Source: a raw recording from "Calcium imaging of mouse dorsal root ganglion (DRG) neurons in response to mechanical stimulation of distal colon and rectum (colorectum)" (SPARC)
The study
The authors image mouse dorsal root ganglia (DRGs) ex vivo, still connected to the colorectum, to characterize how colorectal sensory neurons respond to mechanical and chemical stimuli and where they lie in the ganglia.

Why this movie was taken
It is one of many recordings in the collection, not chosen for what it shows, and may be uneventful. It shows an L5 DRG of mouse 20201006 (saline group). VGLUT2 sensory neurons express GCaMP6f, brighter when calcium rises. From the file name, the stimulus is graded colorectal distension (15 to 60 mmHg); onset times are not recorded. Only a small share of the neurons serve the colon. "Lyr2" probably means a second focal layer, but this is not stated. Left: widefield fluorescence, reduced in size. Right: the same field, aligned, showing each spot's rise over baseline relative to its surroundings (black none, white 6%), lightly smoothed. It hides field-wide changes; focus shifts, movement or debris can light it up, and rings or crescents are probably dust. One frame in 7 of 1225 was kept (175), so brief events can be missed. No time stamps; complete recordings of this series last about 30 to 35 s. Scale unknown.

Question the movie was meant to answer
Do any neurons in this ganglion change their calcium signal during colorectal distension, and if so, which, when and for how long?

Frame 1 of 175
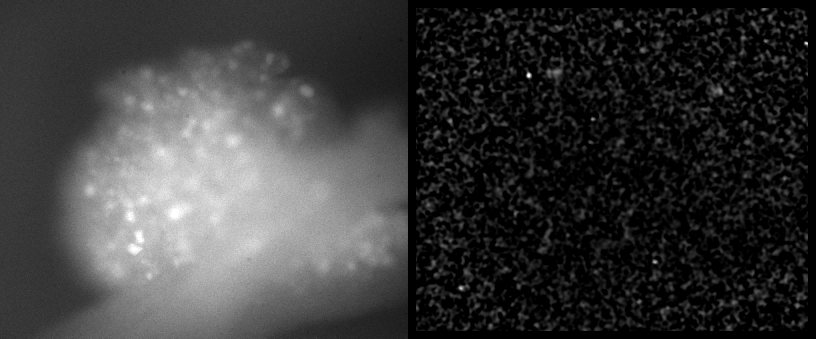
The L5 dorsal root ganglion holds the cell bodies of sensory neurons, packed here as round somata in a rounded mass and in a second cluster beside the paler tissue that is probably nerve or root. Each neuron is pseudounipolar: one axon branch runs to the periphery, the other to the spinal cord. In colorectal afferents, stretch of the gut wall opens mechanosensitive channels in the endings. If the resulting spikes invade the soma, voltage-gated channels admit calcium and GCaMP6f brightens. Graded distension therefore asks which few of these VGLUT2 neurons serve the colorectum, and at what pressures they fire; most neurons probably supply other targets and should stay silent.

For now the ganglion looks close to rest. Several somata are bright, notably a tight group near one edge, yet they do not stand out in the change map, so their brightness more likely reflects high reporter expression, shallow depth or steadily raised calcium than a new response. A weak patch coincides with a soma in the lobe nearest the nerve-like tissue, and another lies at the ganglion's upper margin; both are too faint to call activity from one frame. The sharpest points are smaller than somata, and some fall off the ganglion or on specks, so they are probably debris.

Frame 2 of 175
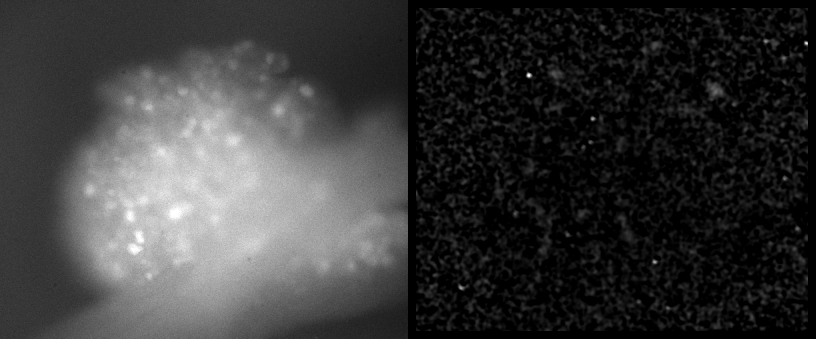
The ganglion stays near rest, with no soma showing a clear new calcium rise. If this recording has the usual length, only about 0.2 s separates the two frames, enough for a GCaMP6f transient to begin but too short to judge a sustained response.

The one candidate is still the bright soma in the lobe nearest the nerve-like tissue. Its weak patch persists and is slightly more distinct against a quieter background, which makes random noise a less likely explanation. This neuron may hold slightly raised calcium from low-rate ongoing firing, but a small focus or position shift of such a bright cell would look similar. Without a stimulus time, the signal cannot be tied to distension. The patch at the upper margin has not strengthened.

The tight group of bright somata still shows no rise, which supports stable brightness rather than new activity. The crescent outside the ganglion's lower edge coincides with a dark speck, so it is probably dust.

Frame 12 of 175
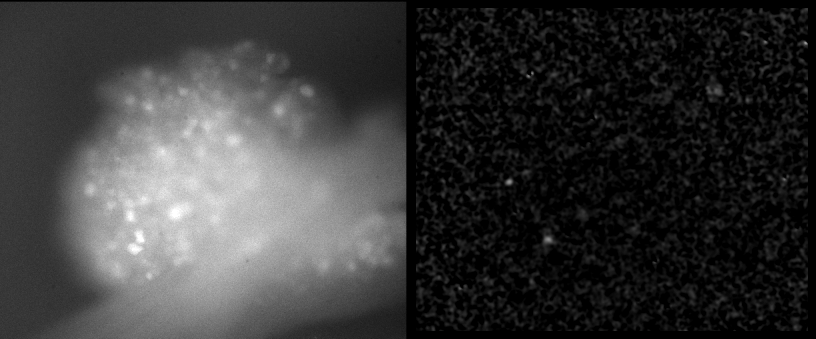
One small neuron on the ganglion's outer flank fires, giving two quick calcium rises. Its soma is about half as wide as the bright cell beside it and barely visible at rest. It brightens by about 5% at frame 6, dims by 8, reaches about 6% at 10 and is fading by 12. Each abrupt rise and slower fall, about a second or less at the usual recording length, suits calcium entry during one or a few spikes, then clearance. Neighbouring somata stay flat, which argues against a focus change.

From frame 8 the tissue shifts slightly and holds a new position. This ganglion's other recording shows the same shift at the same frame, so it is probably the first distension step tugging the ganglion, though no pressure trace confirms it. The neuron's first rise comes about 0.4 s before the shift, so its firing was probably under way already.

A weaker, broader patch rises at the tight bright group between frames 7 and 12. It starts with the shift and barely exceeds noise, so movement or focus could explain it. The lobe soma near the nerve is essentially unchanged, and most neurons remain quiet.

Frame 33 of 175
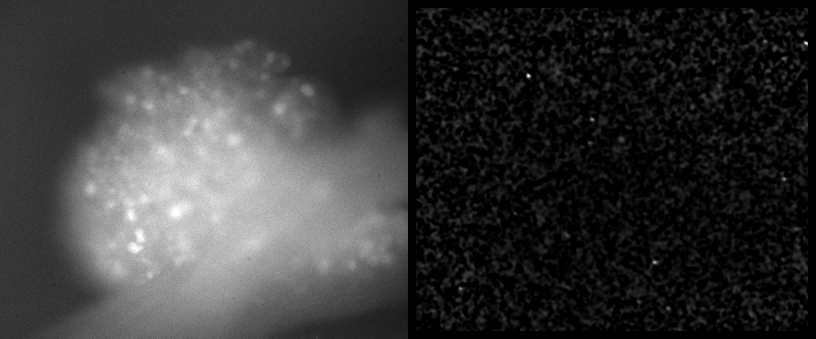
The neuron on the outer flank keeps firing in short, separate bursts. Three more rises of 5 to 6% peak at the same soma near frames 18, 22 and 28, each up within a frame or two and cleared within several more. With the two before, it has fired five times at intervals of roughly 0.7 to 1.6 s. In the same kind of preparation GCaMP6f resolves single spikes up to about 4 Hz (PMC6513768), so each rise may be one spike or a brief burst. The soma keeps its place while the fixed specks shift, and its neighbours stay flat, so neither movement nor focus explains the rises.

The tissue, displaced since frame 8, is back at its starting place by 33. That hold lasted about 4 to 5 s, close to the 5 s pressure steps used in the earlier work, so it was probably the first distension step. The neuron falls silent at about the same time, but because it fired before the step began, the link to pressure is weak.

The patch at the tight bright group fades to nothing by 26 while the tissue is still displaced, so it may have been one small calcium rise or a focus drift. The lobe soma's patch also fluctuates and is lost by 33, weakening my idea of steadily raised calcium there.

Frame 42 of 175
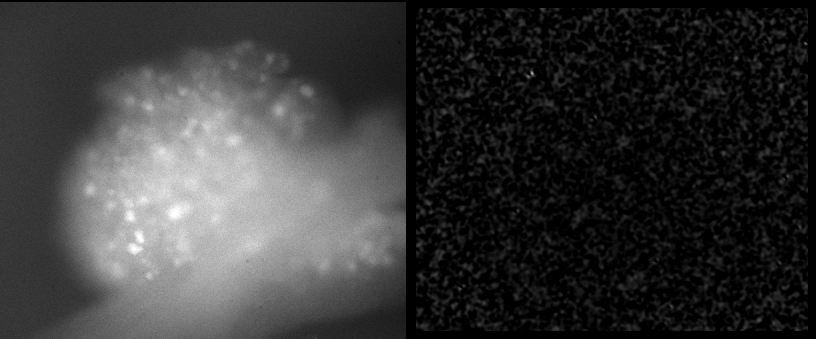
The outer-flank neuron is silent here, and no other neuron shows a convincing calcium rise. Its soma stays at baseline for about 1.5 s at the usual recording length, roughly as long as the longest gap between its earlier rises, so its firing has at least paused. A point visible at frames 35 to 37 lies further along the flank, several soma widths from the neuron. It is smaller than a soma and splits at 41 with the other sharp points when the tissue shifts, so it is a fixed speck and not this cell.

The lobe soma near the nerve regains a faint patch around 35 to 37, then loses it. This could be low-rate firing, but it barely exceeds background flicker. A weak glow over the large bright soma in the main mass appears at 41 and 42, coinciding with the shift, so movement is the safer explanation unless it persists.

At frame 40 the tissue is displaced again, in the same direction and slightly further than before, after roughly 1.5 s at its starting place. This ganglion's other recording and one from an L6 ganglion of another mouse shift at the same frame, so this is probably the onset of a second, higher distension step. No soma answers it at once.

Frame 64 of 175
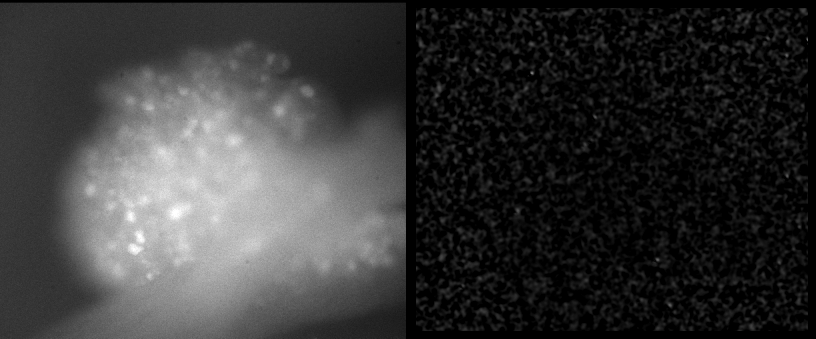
The ganglion's neurons stay quiet through this stretch, roughly 4 s at the usual recording length, although the colorectum is probably being held distended. The tissue keeps the displaced position it took at frame 40, about 40% further than the first displacement, as a higher pressure step would produce. The outer-flank neuron stays at baseline. A pressure-coding afferent should fire at least as strongly at the higher step, so its earlier bursts were probably ongoing activity or served another target, although adaptation is possible.

The weak glow over the large bright soma in the main mass is gone by frame 46 and does not return, so it was probably movement rather than firing. The faint point at 64 is the fixed speck further along the flank.

Such silence is expected in L5. In mouse, most distal-colon sensory neurons lie in L6, with only a few scattered in L5 (PMC11263295), and in functional recordings L5 held 0.9% of lumbosacral colorectal afferents, all high-threshold (PMC6513768). This step may also be below their threshold, and sparse spikes could be lost in widefield haze.

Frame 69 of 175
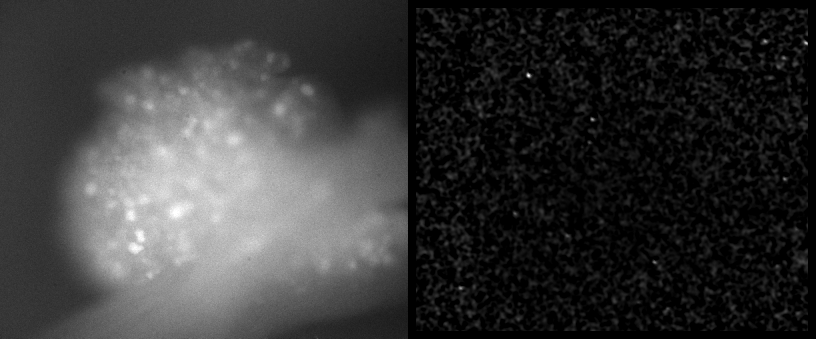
The neurons remain quiet: no soma shows a calcium rise over this interval, about 1 s at the usual recording length. The bright cells near the ganglion's edge, the soma in the lobe beside the nerve-like tissue and the outer-flank neuron all stay flat, so nothing here suggests firing as stretch is released.

What does change is the ganglion's position. Between 64 and 65 it starts to step back, and by 68 it has returned to its starting place. Sharp points on and off the ganglion make the same step and strengthen together from about 66 to 69. The faint speck on the flank moves with them while the somata hold their places.

This second displacement lasted about 4 to 5 s, like the first. Two holds of equal length, separated by a short return, fit pressure steps pulling on the ganglion through the nerve better than bath flow or stage drift, although no pressure trace confirms it.

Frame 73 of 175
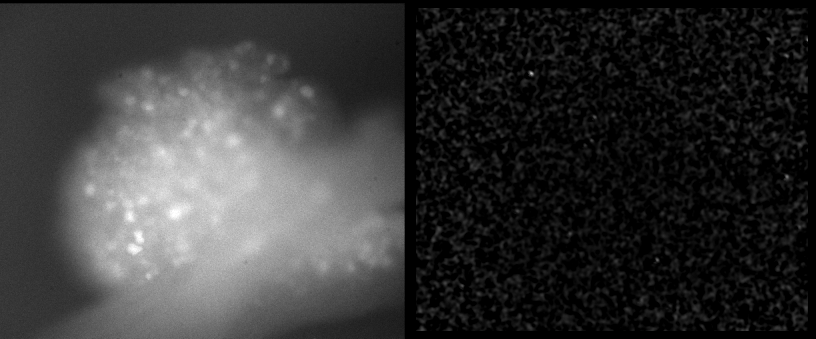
The ganglion's neurons remain quiet as the gut is probably stretched a third time: no soma brightens in the main mass, the upper lobe or the cluster beside the nerve-like tissue, and the outer-flank neuron stays at baseline. At the usual recording length this covers less than a second. A GCaMP6f rise from a spike burst could begin in that time and should then outlast a single frame, but none does. Single spikes in dim or deep cells could still be missed.

The sharp points fade together between frames 71 and 73, on and off the ganglion, including the fixed speck on the flank, because the tissue moves against them. By 73 it is displaced again in the same direction, further than at the second hold, after the same return of roughly 1.5 s. A repeated, regularly timed and growing displacement is what a rising staircase of distension pressures should produce. If so, this onset recruits no cell body in this focal plane within the first fraction of a second.

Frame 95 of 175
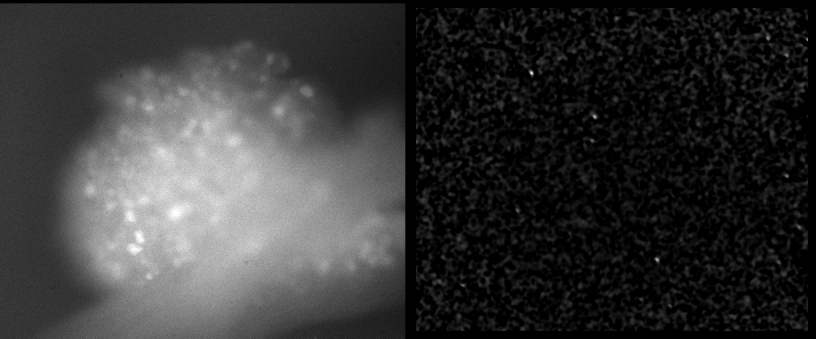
The ganglion's neurons stay quiet for another roughly 4 s at the usual recording length, probably throughout a third distension step. No soma in the main mass, the upper lobe or the cluster beside the nerve-like tissue brightens, and the outer-flank neuron remains at baseline. Slowly adapting colorectal afferents, known from other work to keep firing while the gut wall is held stretched, would be expected to build somatic calcium over such a period. None is visible in this focal plane, although weak firing or deep cells could be missed.

The tissue holds the displaced position it took at frame 73, so this silence accompanies a steady pull and not a moving picture. The only lasting signals are sharp points, which persist to 95. Two of them lie over the upper main mass, where neurons are present, but they are smaller than somata and strengthen with points off the ganglion. Shared timing across unrelated sites fits fixed specks uncovered by displacement, not several afferents recruited together.

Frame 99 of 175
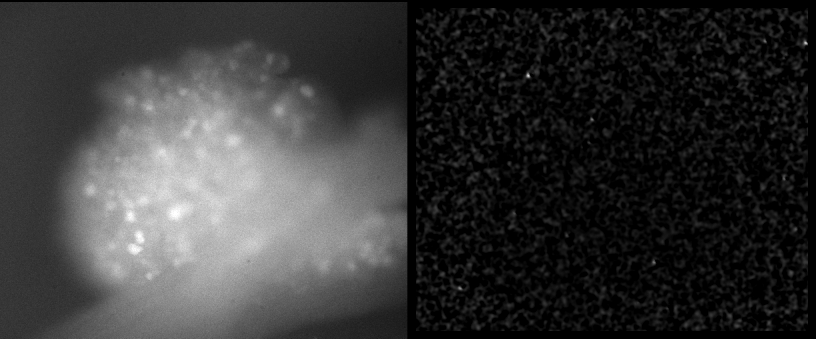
The ganglion's neurons stay quiet over this interval, less than a second at the usual recording length. No soma in the main mass, the upper lobe or the cluster beside the nerve-like tissue gains a calcium rise, and the outer-flank neuron stays silent, so the probable end of the third distension step triggers no visible firing.

The ganglion itself moves. The sharp points fade at frame 97, the strongest breaks up at 98, and by 99 those that return have stepped together by the same small distance, on and off the ganglion, while the somata keep their places. The step is back toward the starting position, but it covers only about half the displacement, unlike the full returns after the first two holds. The hold lasted about 4 to 5 s, as before. Incomplete return would fit tissue that has been stretched further and recoils slowly, or a colorectum that has not fully emptied; the frames cannot separate these.

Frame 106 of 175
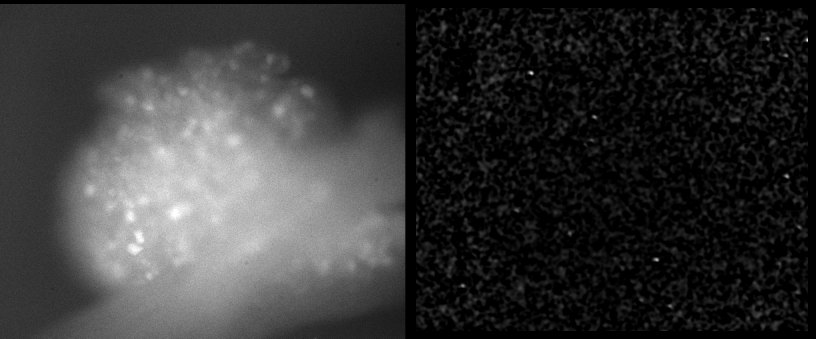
The ganglion's neurons remain quiet as the fourth and largest displacement begins. The tight bright group, the large bright soma in the main mass, the upper-lobe soma, the cluster beside the nerve-like tissue and the outer-flank neuron all stay flat. The interval lasts a second or so at the usual recording length, but the step itself is only a frame or two old, so a response to it might not yet show.

The sharp points weaken and the strongest splits at frame 105; by 106 they are compact again and have stepped together, on and off the ganglion, while the somata hold their places and the image margin widens. Sharing one step makes them specks, not firing cells. The tissue is now about twice as far from its starting place as during the first hold, and this ganglion's other recording and one from an L6 ganglion shift at the same frame. Four displacements of growing size match the four pressures of the graded protocol, so this is probably the highest step; slow drift would not give such a regular staircase.

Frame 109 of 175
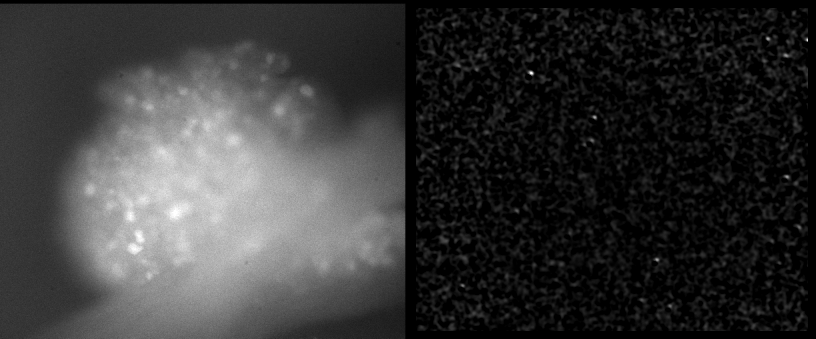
The ganglion's neurons stay quiet for another half-second or so at the usual recording length, just after what is probably the highest distension step begins. No soma in the main mass, the upper lobe or the cluster beside the nerve-like tissue gains a calcium rise, and the outer-flank neuron stays at baseline. A rapidly adapting afferent fires most at the onset of stretch, so this is when one would be expected to show; a slower recruitment needs a longer view.

The tissue holds its position after the step at 106, because the sharp points keep their places. Two of them over the upper main mass are clear by 108 and 109, but they are smaller than a soma and brightened with points off the ganglion, so fixed specks explain them better than two neurons firing. A faint patch that appears at 108 lies off the ganglion, where there are no cell bodies.

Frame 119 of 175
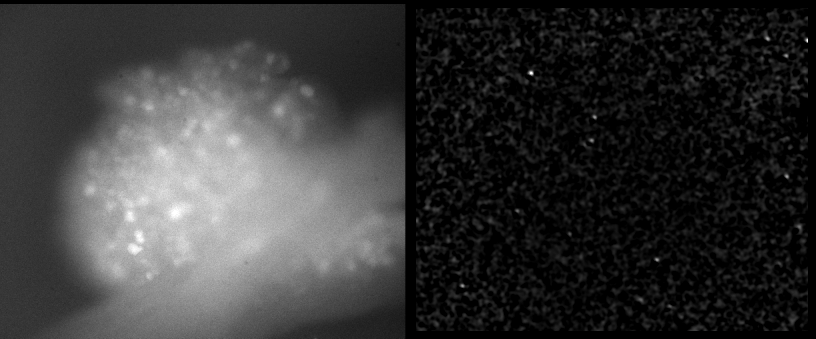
The ganglion's neurons stay quiet for nearly 2 s at the usual recording length, probably while the colorectum is held at its highest pressure. No soma in the main mass, the upper lobe or the cluster beside the nerve-like tissue shows a calcium rise that lasts, and the outer-flank neuron, which fired early in the recording, stays at baseline. Its silence at the largest displacement makes it an unlikely reporter of distension. High-threshold afferents, the only class found in L5 in earlier recordings (PMC6513768), should fire now if any lie in this focal plane.

This silence is informative because the ganglion holds still: the sharp points keep their places with no common step, so movement is unlikely to hide a response. One point over the upper main mass strengthens by 117 to 119, but it is much smaller than a soma and sits where a fixed speck should be.

Quiet somata do not prove quiet endings. In other work, some sensory spikes are filtered at the axon's branch point within the ganglion (PMC9847955), so peripheral firing here could escape detection.

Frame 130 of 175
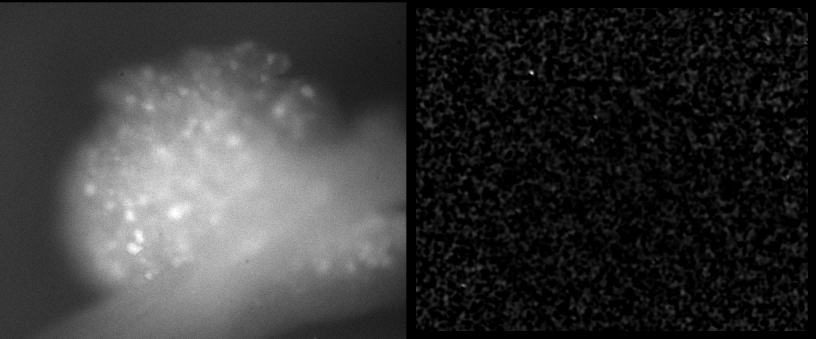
The ganglion's neurons stay quiet for another 2 s or so at the usual recording length, through the rest of the fourth and largest hold. The tight bright group, the large bright soma, the cells beside the nerve-like tissue and the outer-flank neuron all stay flat, so no visible cell body has fired under the three larger displacements. A faint, soma-sized ring flickers over the ganglion's upper flank around frames 122 and 123 and is gone by 125. GCaMP6f in a firing neuron should fill the soma and decay over several frames, so a drifting out-of-focus particle or noise is more likely.

The tissue holds its position until 129, then starts to shift back: by 130 the sharp points fade together, on and off the ganglion, and the image margin narrows. This hold too has lasted about 4 to 5 s. Its end probably marks release of the highest pressure, and no neuron responds at that moment.

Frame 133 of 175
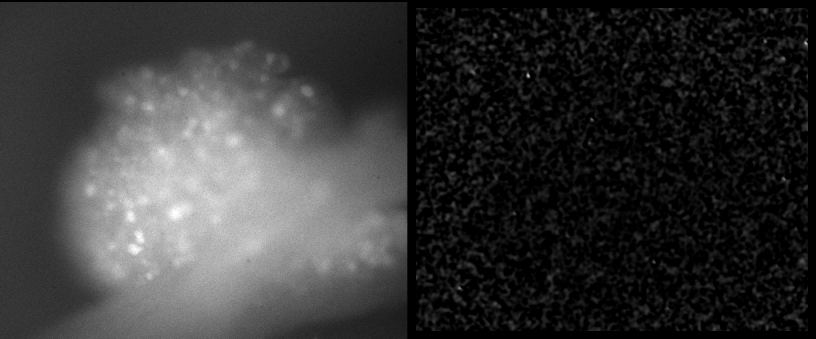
The ganglion's neurons stay quiet for another half-second or so at the usual recording length, just after the probable release of the highest pressure. The tight bright group, the large bright soma, the upper-lobe soma, the cells beside the nerve-like tissue and the outer-flank neuron gain no soma-sized calcium rise. A spike burst triggered at once by the release could start a GCaMP6f transient in this time, but the interval is too short to say anything about delayed firing.

The tissue completes the return that began at 130. The strongest sharp point splits at 131 and is compact again by 132, displaced by the same small amount as its neighbours, while the somata keep their places; all then hold at 133. The ganglion stops a little short of halfway back to its starting place, about where it stood after the third hold, so some stretch or repositioning of the preparation remains. A faint patch appearing at 133 lies off the ganglion, where there are no cell bodies.

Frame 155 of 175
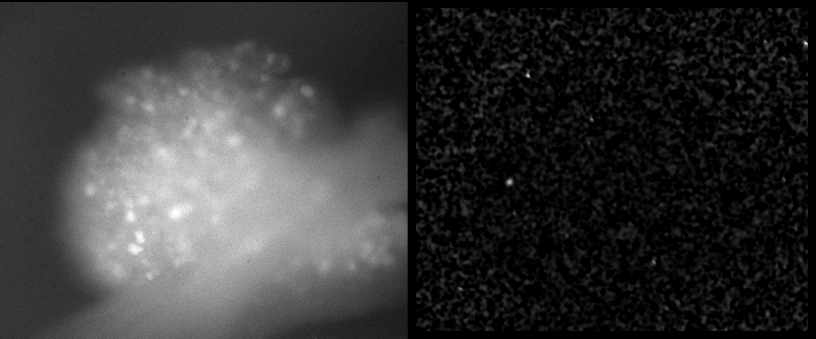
The small outer-flank neuron fires again, in its strongest burst, after more than 100 quiet frames, about 20 s at the usual recording length. Its calcium starts to climb at frame 142, rises unevenly, stays near 10% above rest from 148 to 153 and is much weaker by 155. This is the same soma that gave five smaller rises before frame 32. Calcium that builds over about a second and peaks at nearly twice the height of those rises suggests a longer or faster spike train, with influx outpacing clearance until the train ends.

Movement is a poor explanation, because the sharp points keep their places throughout, and no other soma joins in.

The burst begins roughly 2 s after the last and largest displacement was released, while the tissue is still. The cell was silent through the three larger displacements, so its firing does not follow gut stretch in any graded way. Ongoing activity, or an afferent of another target, is the simplest reading; a delayed response to release is possible but unsupported by the earlier releases. Its early decline argues against sustained firing.

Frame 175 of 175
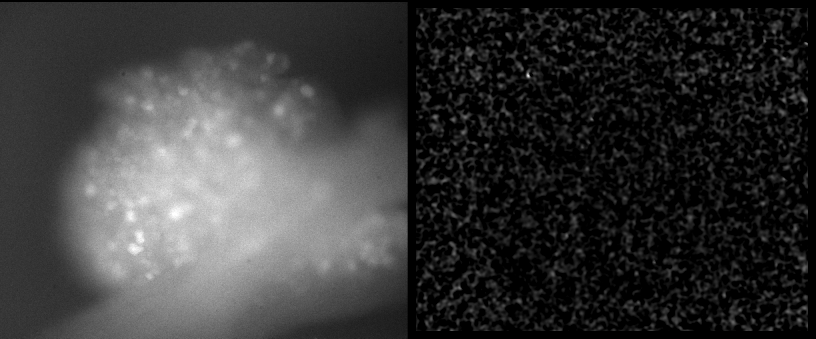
The outer-flank neuron clears its calcium, then fires once more, weakly. Its signal has almost gone by frame 158 and stays near background through 162 to 168, so the strong burst lasted about 3 s at the usual recording length, and calcium influx had stopped well before then. A smaller rise of about 4% returns at exactly the same site at 171, roughly 4 s after the strong peak, and is decaying by 175. Its height and quick onset resemble the five early rises, so it is probably the same low-rate firing. The sharp points keep their places, so sideways movement does not explain it.

The tissue stays still, a little short of halfway back from its largest displacement, and no pressure step appears to accompany either rise. That supports intermittent, ongoing activity rather than a rapidly adapting afferent following pressure changes, though only a pressure record could settle it. No other soma responds convincingly. The recording therefore ends with one active neuron, firing early and late, and no cell that visibly follows distension in this focal plane.

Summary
The L5 ganglion holds the cell bodies of pseudounipolar sensory neurons. Gut stretch can make colorectal afferents spike; spikes that invade the soma open calcium channels, and GCaMP6f reports the entry. Times below assume 30 to 35 s for the whole recording, about 0.2 s per frame.

One small neuron on the outer flank is active. It gives five brief calcium rises of 5 to 6%, peaking near frames 6, 10, 18, 22 and 28, and is then silent for over 100 frames, about 20 s. It fires most strongly from 142 to 158, near 10% at 148 to 153, and again weakly at 171. All occur at one soma, while its neighbours stay quiet and the fixed specks move independently. A separate faint point further along the flank is a speck.

The ganglion is displaced four times, from about frames 8 to 31, 40 to 64, 73 to 97 and 105 to 129. Each hold lasts about 4 to 5 s and each is larger than the last, the fourth about twice the first. The same staircase appears in the other recording of this ganglion, and its later steps in an L6 distension recording from another mouse; two fluid-flow recordings lack it. It matches the four 5 s steps of 15 to 60 mmHg described for such preparations (PMC6513768), so it probably marks the distensions.

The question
The movie answers in large part. One neuron changes its calcium signal, for under a second or so at each early rise, about 3 s in the late burst, and briefly at 171. Its firing does not follow distension: the first rise precedes the first displacement by about 0.4 s, it is silent during the three larger displacements, and the burst starts roughly 2 s after the last release. No soma shows a convincing rise locked to a step or sustained through one. A weak, broad patch at the tight bright group around frames 7 to 19 begins with the first displacement but does not recur with larger ones; it remains unresolved.

Among the frames shown again, 1, 42, 95 and 119 show no convincing firing; the last three fall within probable distensions. Frame 175 falls in the decay of the last rise. Pressure itself was not recorded with this file, so the step times are inferred. Deep cells, single spikes, field-wide changes and events between sampled frames could be missed, so silence is not proof of no response. Few colorectal afferents are expected here: L5 held 0.9% of those found in earlier recordings, all high-threshold (PMC6513768).

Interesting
1. The active neuron fires in separate brief rises, pauses about 20 s, then bursts without matching pressure. It could be spontaneously active, serve another organ, or respond late to release. I am confident of the firing and its mismatch with the displacements, and unsure of the cause. Repeated distensions with a pressure trace, a no-stimulus recording and retrograde colonic tracing would test this.

2. The ganglion's displacement may serve as a stimulus clock: four holds of growing size at fixed times, with only partial return after the third and fourth. The pattern is secure and its link to pressure strong but indirect. Compare registration offsets with pressure, and tug the nerve without distending the gut to see whether pulling alone fires any cell.

3. Resting brightness differs greatly between somata and stays nearly stable, while the one clearly active cell is barely visible at rest. This could reflect reporter level, depth or resting calcium. The difference is clear, its cause unknown. A calcium-insensitive co-reporter, optical sectioning, and calcium-free or ionophore calibration could separate these, followed by marker staining.

